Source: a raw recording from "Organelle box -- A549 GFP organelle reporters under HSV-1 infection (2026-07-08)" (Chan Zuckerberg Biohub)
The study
Live A549 human lung adenocarcinoma cells, each well carrying one GFP-tagged organelle marker, are left uninfected or given mCherry-tagged herpes simplex virus 1 (HSV-1) at MOI 3, then imaged on a spinning-disk confocal.

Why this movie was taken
It is one of 32 infected fields (wells B4, C4) with this marker, beside 18 uninfected fields (A4, D4), collected to follow organelles during infection; it was not chosen for what it shows. Four panels show one field: top left, GFP-PEX3 (peroxisomes), maximum projection that may not span the cells' whole depth; top right, label-free phase, one plane; bottom left, viral mCherry, which fills infected cells, one plane; bottom right, Hoechst (DNA), one plane. There are 7 frames, at 0, 3, 6, 9, 12, 15 and 18 h after virus was added; 0.351 µm per pixel. Contrast is fixed; fluorescence is reduced in size with gamma 0.7, and the brightest parts can saturate. Bleaching, drift and focus are uncorrected. Cells can move, divide or detach unseen between frames. Fields of one well may overlap and are not independent replicates.

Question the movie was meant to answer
Do the mCherry signal, the peroxisome marker, the nuclei and the cells' shape or number change over 18 h after virus addition, and if so, when and in which cells?

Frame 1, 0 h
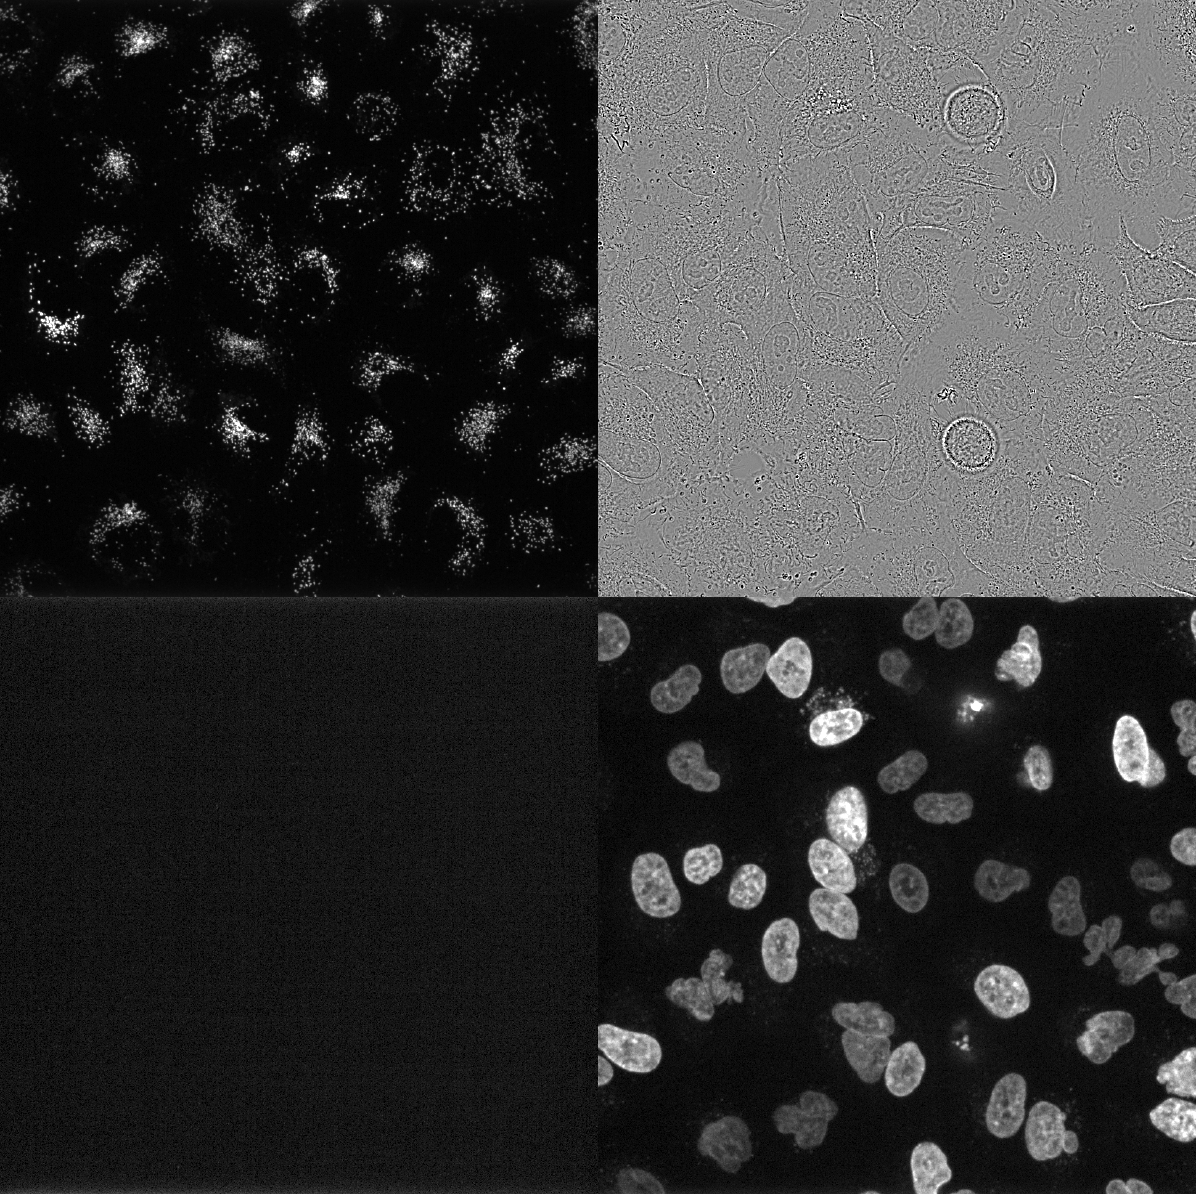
These A549 lung carcinoma cells are the host for an HSV-1 infection that has only just begun. PEX3 is a peroxisomal membrane protein that helps bring other membrane proteins into the organelle, so GFP-PEX3 marks individual peroxisomes. These organelles oxidise very-long-chain fatty acids, handle peroxide, make ether-lipid precursors and carry MAVS, an antiviral signalling adaptor. In other work, herpesviruses alter peroxisome number, while HSV-1 replicates its DNA in the nucleus, pushes host chromatin to the rim and rounds cells up. The movie can test whether peroxisomes and nuclei change as viral mCherry accumulates.

At 0 h no cell has mCherry above background, as expected before viral gene expression; incoming particles would probably be too faint to see, so this does not show which cells have taken up virus. Peroxisomes are discrete puncta, mostly gathered beside the nucleus, probably around the microtubule-organising centre, and more scattered in a few broad cells. Most cells are flat and spread, with textured oval nuclei; several nuclei are already lobed or irregular, a baseline trait that cannot be blamed on infection. Two cells are round, with only small bright DNA spots in the imaged plane: they may be dying, or in mitosis with most chromatin out of plane.

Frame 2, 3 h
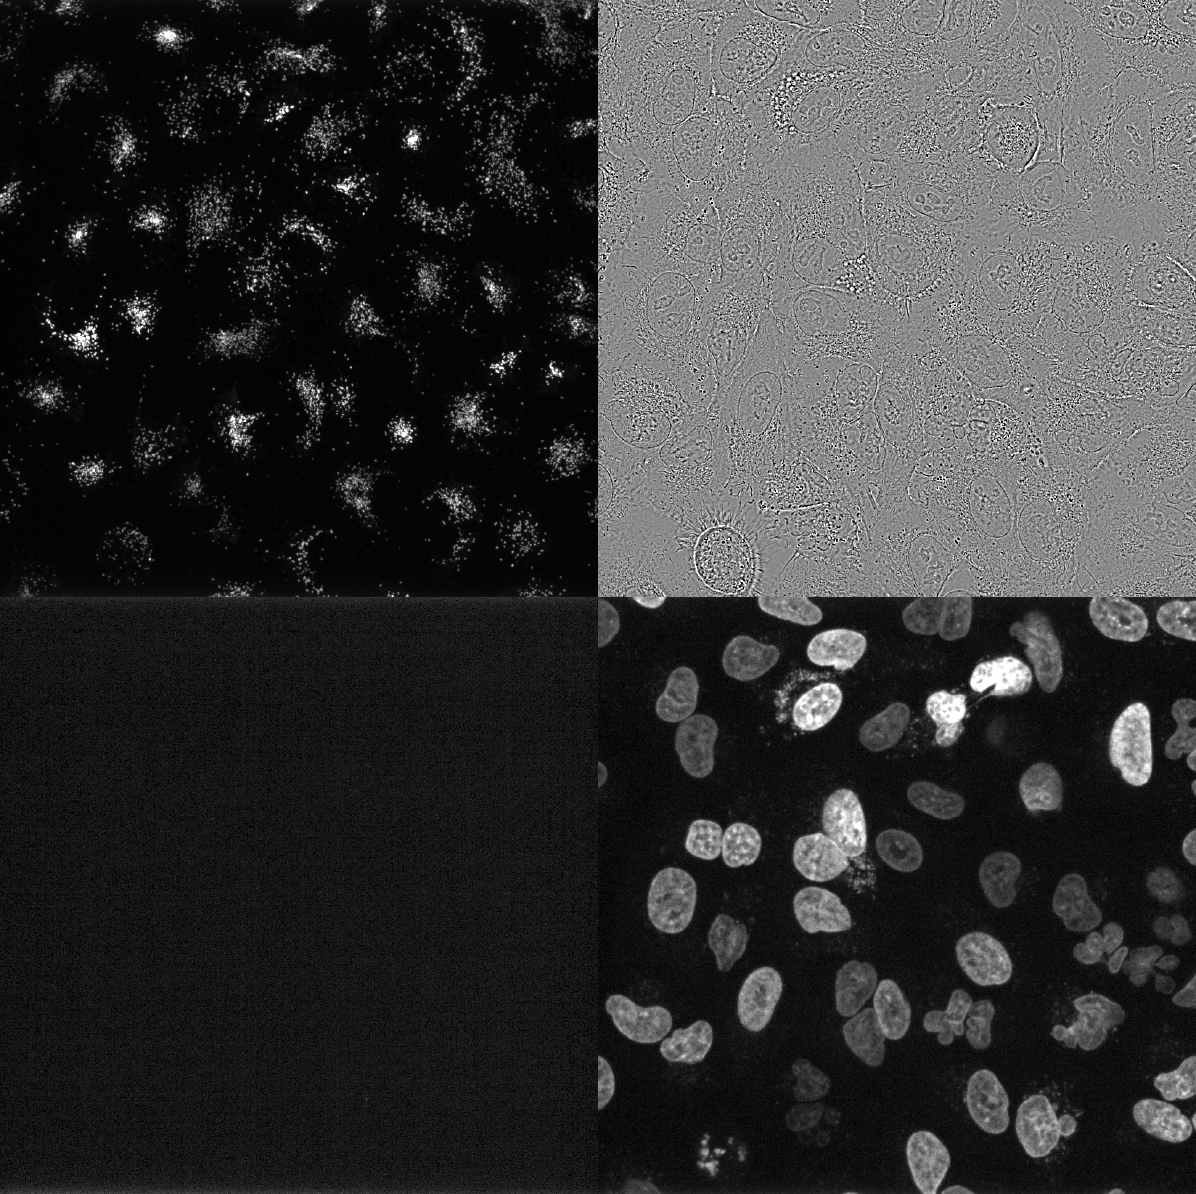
Infection is still silent at the level of viral protein: no cell has mCherry above background, so at 3 h the reporter cannot yet tell infected cells from uninfected ones. What the cells are visibly doing is rounding, re-spreading and probably dividing. Neither round cell from 0 h is still fully round. Beside the first site lie two very bright nuclei joined by a thin DNA strand, probably daughters linked by a chromatin bridge; a compact, rimmed cell with almost no DNA in plane lies there too, so that round cell may instead have only partly flattened. At the second site are small, lobed nuclei, as might follow faulty segregation. This leans towards mitosis over death for those earlier round cells, though any division fell between frames.

Another cell has now rounded up, held by retraction fibres, where a spread cell with an irregular nucleus sat before. Its peroxisomes are scattered through the round body rather than clustered, as expected if mitosis dismantles the interphase microtubule array. Elsewhere peroxisomes remain discrete puncta, mostly juxtanuclear, and nuclei keep their texture, so no virus-related remodelling is evident.

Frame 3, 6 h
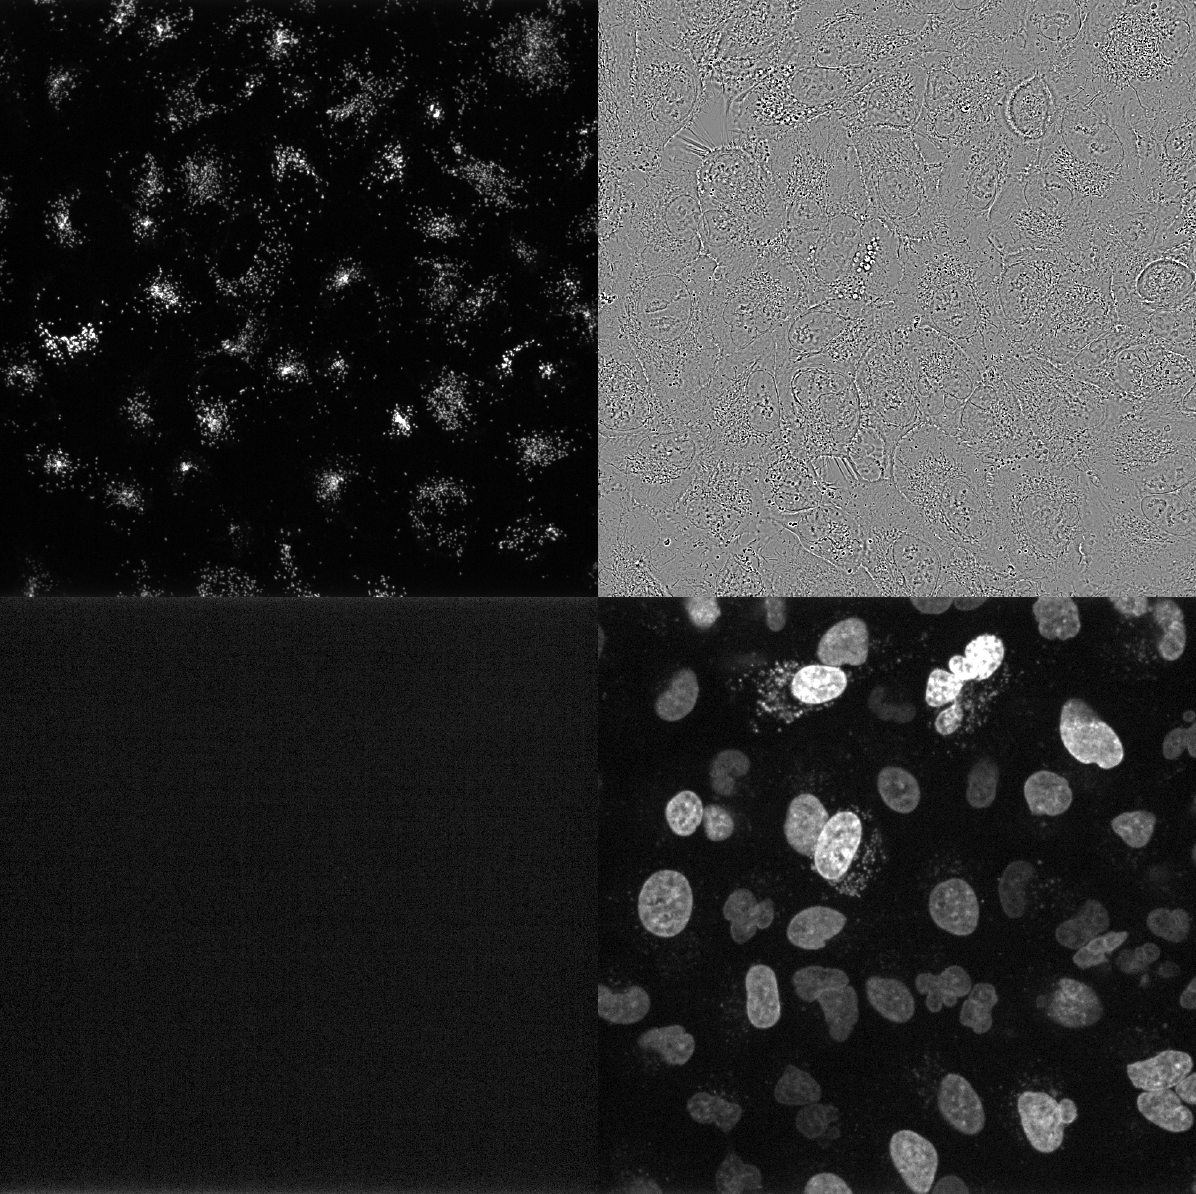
Viral gene expression is only now reaching the limit of detection. One broad cell with widely scattered peroxisomes carries a trace of mCherry, too faint to see without averaging over its area; every other cell is still at background, so most infected cells cannot yet be identified. The visible activity is still cell division and shape change. The cell that was round at 3 h has flattened, and two dim, irregular nuclei lie near its site; they are probably its daughters, though re-spreading without division is possible. The bright nuclei once joined by a DNA strand now touch, with no strand resolved, as if the daughters never fully separated. Two compact cells have strong rims and little in-plane DNA; one was probably already compact at 3 h, so it has stayed that way rather than just rounded up, and the cause is unclear.

Peroxisomes remain discrete, mostly juxtanuclear puncta. In one cell they form a wider arc of larger-looking puncta, but this is no trend. Extranuclear Hoechst specks have multiplied around the brightest nuclei. Some coincide with phase-visible vesicles, and uninfected cells show similar specks, suggesting dye trapped in acidic compartments rather than viral DNA. Most nuclei keep their texture, without obvious chromatin margination.

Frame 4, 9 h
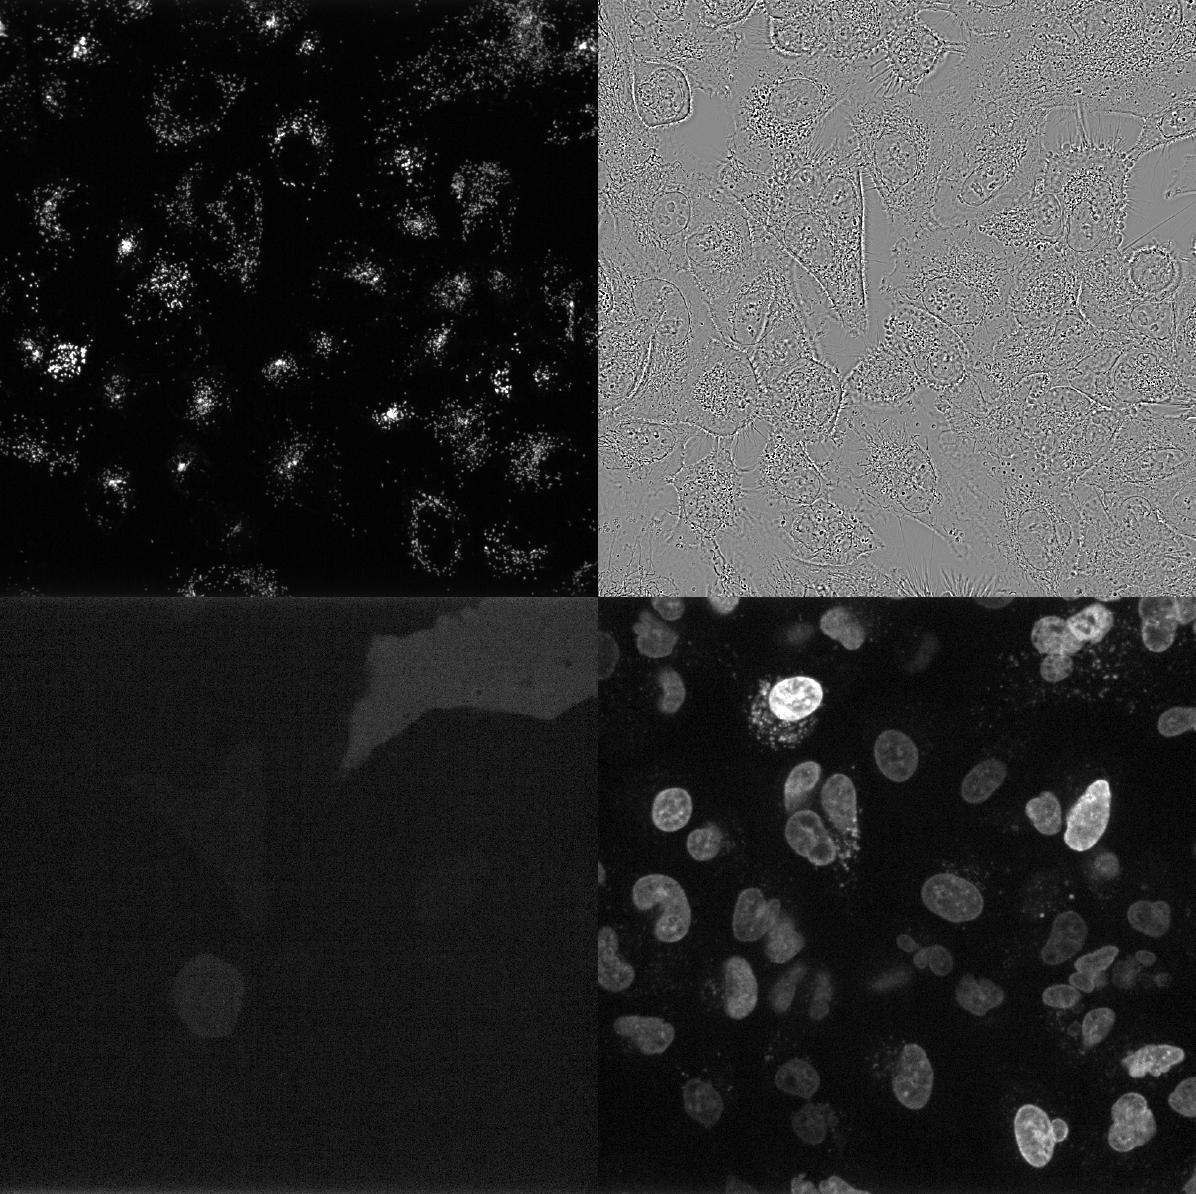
Viral gene expression has become obvious between 6 and 9 h, but unevenly. One broad, flat cell, the one with a trace at 6 h, now clearly contains mCherry, a compact cell has less, an angular cell is barely above background, and several others are at the very edge of detection. At MOI 3 most cells should receive virus, so this spread probably reflects different starting times or rates of expression, as single-cell studies of HSV-1 find (PMC10901367); negative cells may still be infected.

The monolayer is also losing cohesion: cells that were nearly confluent have pulled apart, leaving gaps, sharp edges and retraction fibres. Parallel uninfected fields stay confluent or fill in their gaps over the same hours, so ordinary culture or imaging stress is an unlikely cause. That mCherry-negative cells retract too suggests infection below reporter detection, or signals or tension from infected neighbours.

The brightest infected cell contains clustered, lobed nuclei, one with hollows, and widely scattered peroxisomes. Hollows could be early replication compartments or nucleoli, and this cell already had scattered peroxisomes at 6 h. The faint angular cell also appears to hold about three nuclei. Perinuclear rings of peroxisomes appear in cells without clear mCherry, as in uninfected fields, so no infection-specific rearrangement is established. Hoechst specks surround a very bright, mCherry-negative nucleus, again favouring trapped dye over viral DNA.

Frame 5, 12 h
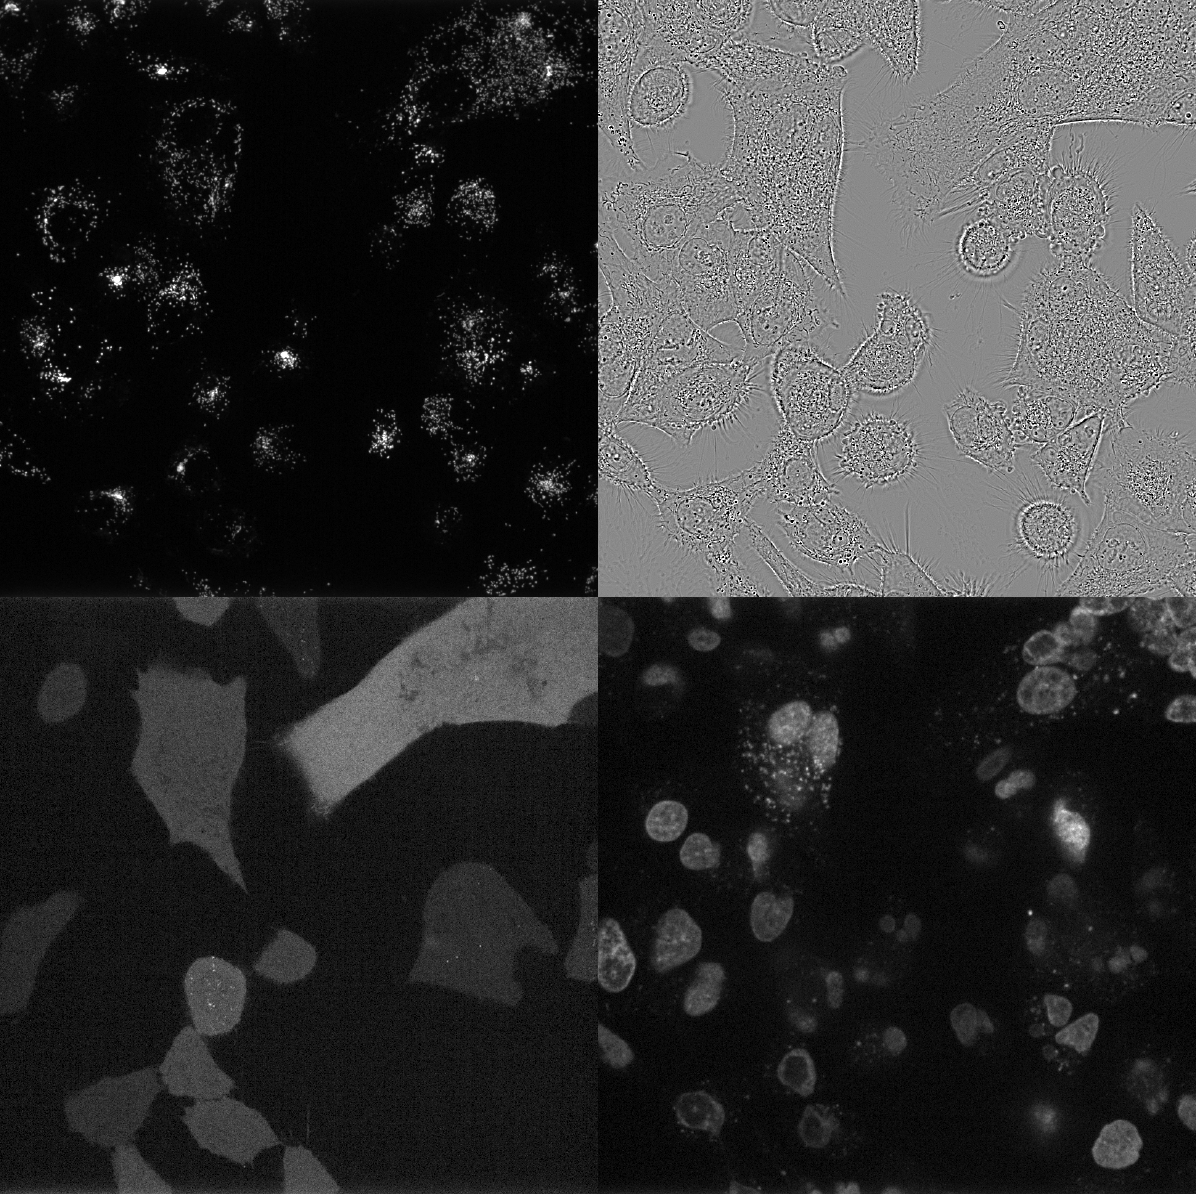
Viral gene expression is now spreading through the population: clearly mCherry-positive cells rise from three to more than a dozen, and the first expresser has brightened further. Cells negative at 9 h were therefore not necessarily uninfected; asynchronous onset now looks likely, although secondary spread cannot be excluded. In the brightest cell, irregular patches exclude mCherry, probably where membrane-bound compartments displace soluble protein.

The second broad positive cell may have fused with a neighbour. At 9 h the faint angular cell lay beside an mCherry-negative cell with a very bright nucleus, speck-filled vesicles and its own ring of peroxisomes; now one continuous mCherry outline covers both sites, with the specks and one large peroxisome array inside it. Movement or overlap remains possible.

Several neighbouring positive cells now have nuclei with a Hoechst-bright rim and a darker centre, a pattern not seen in uninfected fields and the clearest sign so far of host chromatin being pushed aside by viral replication compartments.

Cells have shrunk and pulled further apart. Yet the three roundest, ringed by retraction fibres, lack clear mCherry, so rounding does not track reporter level. Peroxisomes remain discrete, dispersed in the two broadest positive cells but tightly clustered in some compact ones, so their arrangement follows cell shape at least as well as infection.

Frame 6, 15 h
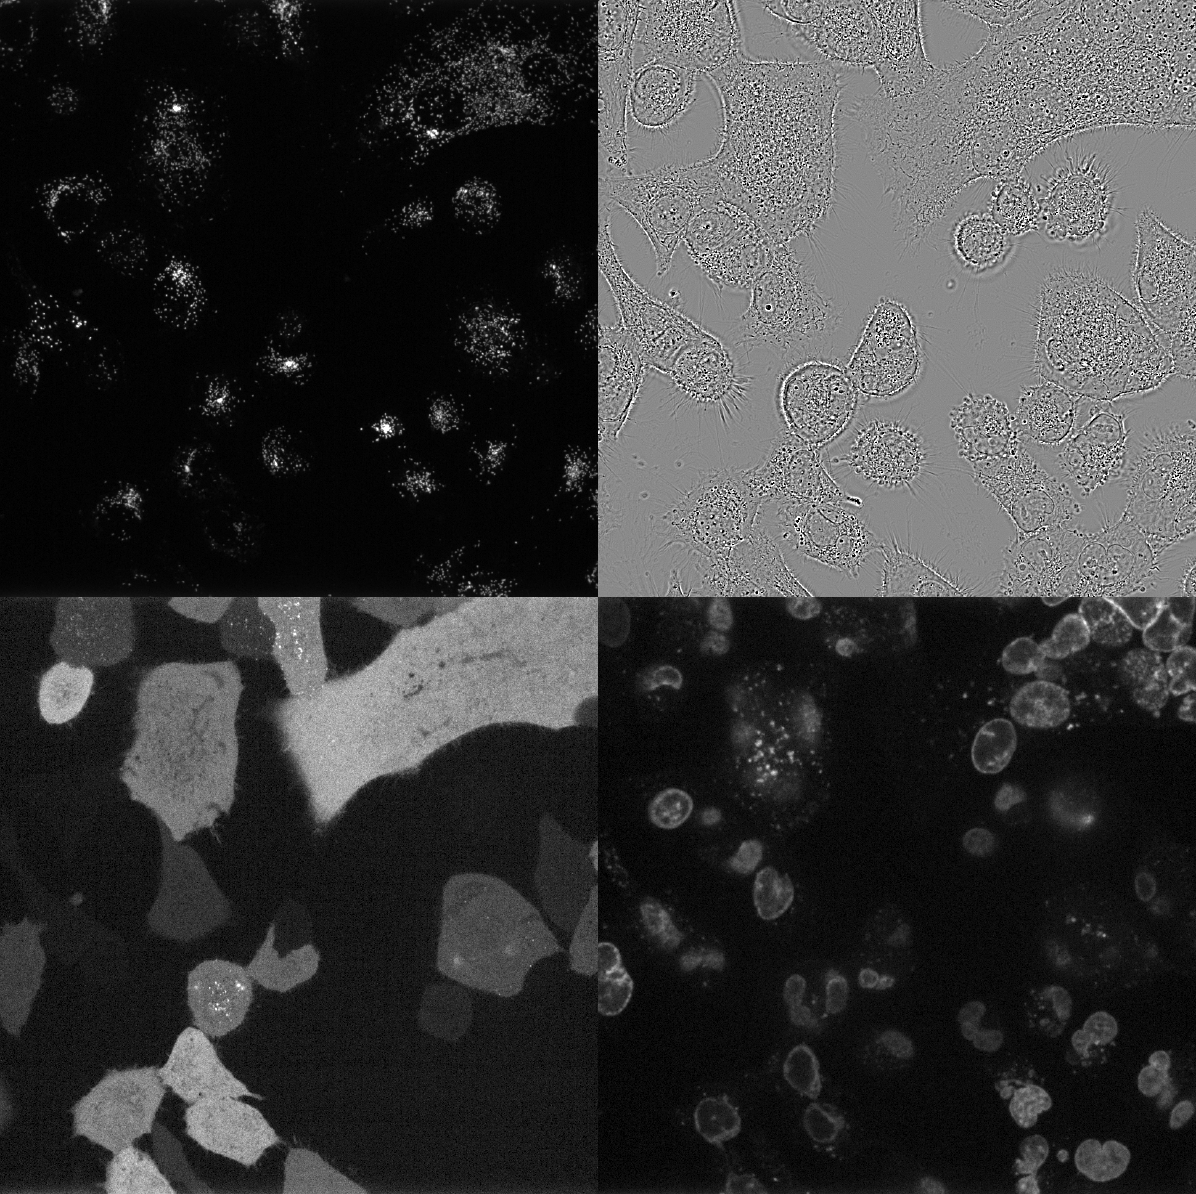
Viral gene expression is accelerating: nearly every cell positive at 12 h is now brighter, and several new cells cross background. The pace differs sharply between cells. A small oval cell climbs from dim to among the brightest, and several compact cells have already caught up with the first expresser. A bright cell curves around a much dimmer neighbour that has its own nucleus and peroxisomes, so contact has not equalised their reporter.

The first expresser has probably fused with a neighbour. At 12 h an mCherry-negative cell with an oval nucleus and a compact peroxisome cluster lay against its edge; that cell's outline is gone, and a rimmed nucleus and a bright peroxisome focus now lie just inside the expresser's continuous mCherry. The second broad cell also gains a bright focus where a cluster lay at its margin, though its nuclei left the focal plane. Overlap could mimic both.

mCherry puncta grow brighter in the rounded positive cell and stand out in one at the upper edge. They may be mCherry persisting in lysosomes or autophagic vesicles, or aggregates; virions cannot be assumed.

More nuclei show Hoechst-bright rims around dimmer interiors, consistent with advancing chromatin displacement. One such nucleus lies in a cell with little or no mCherry, so its reporter may lag, or the rim may be unrelated to infection. One mCherry-negative round cell has probably re-spread, so rounding can be reversible.

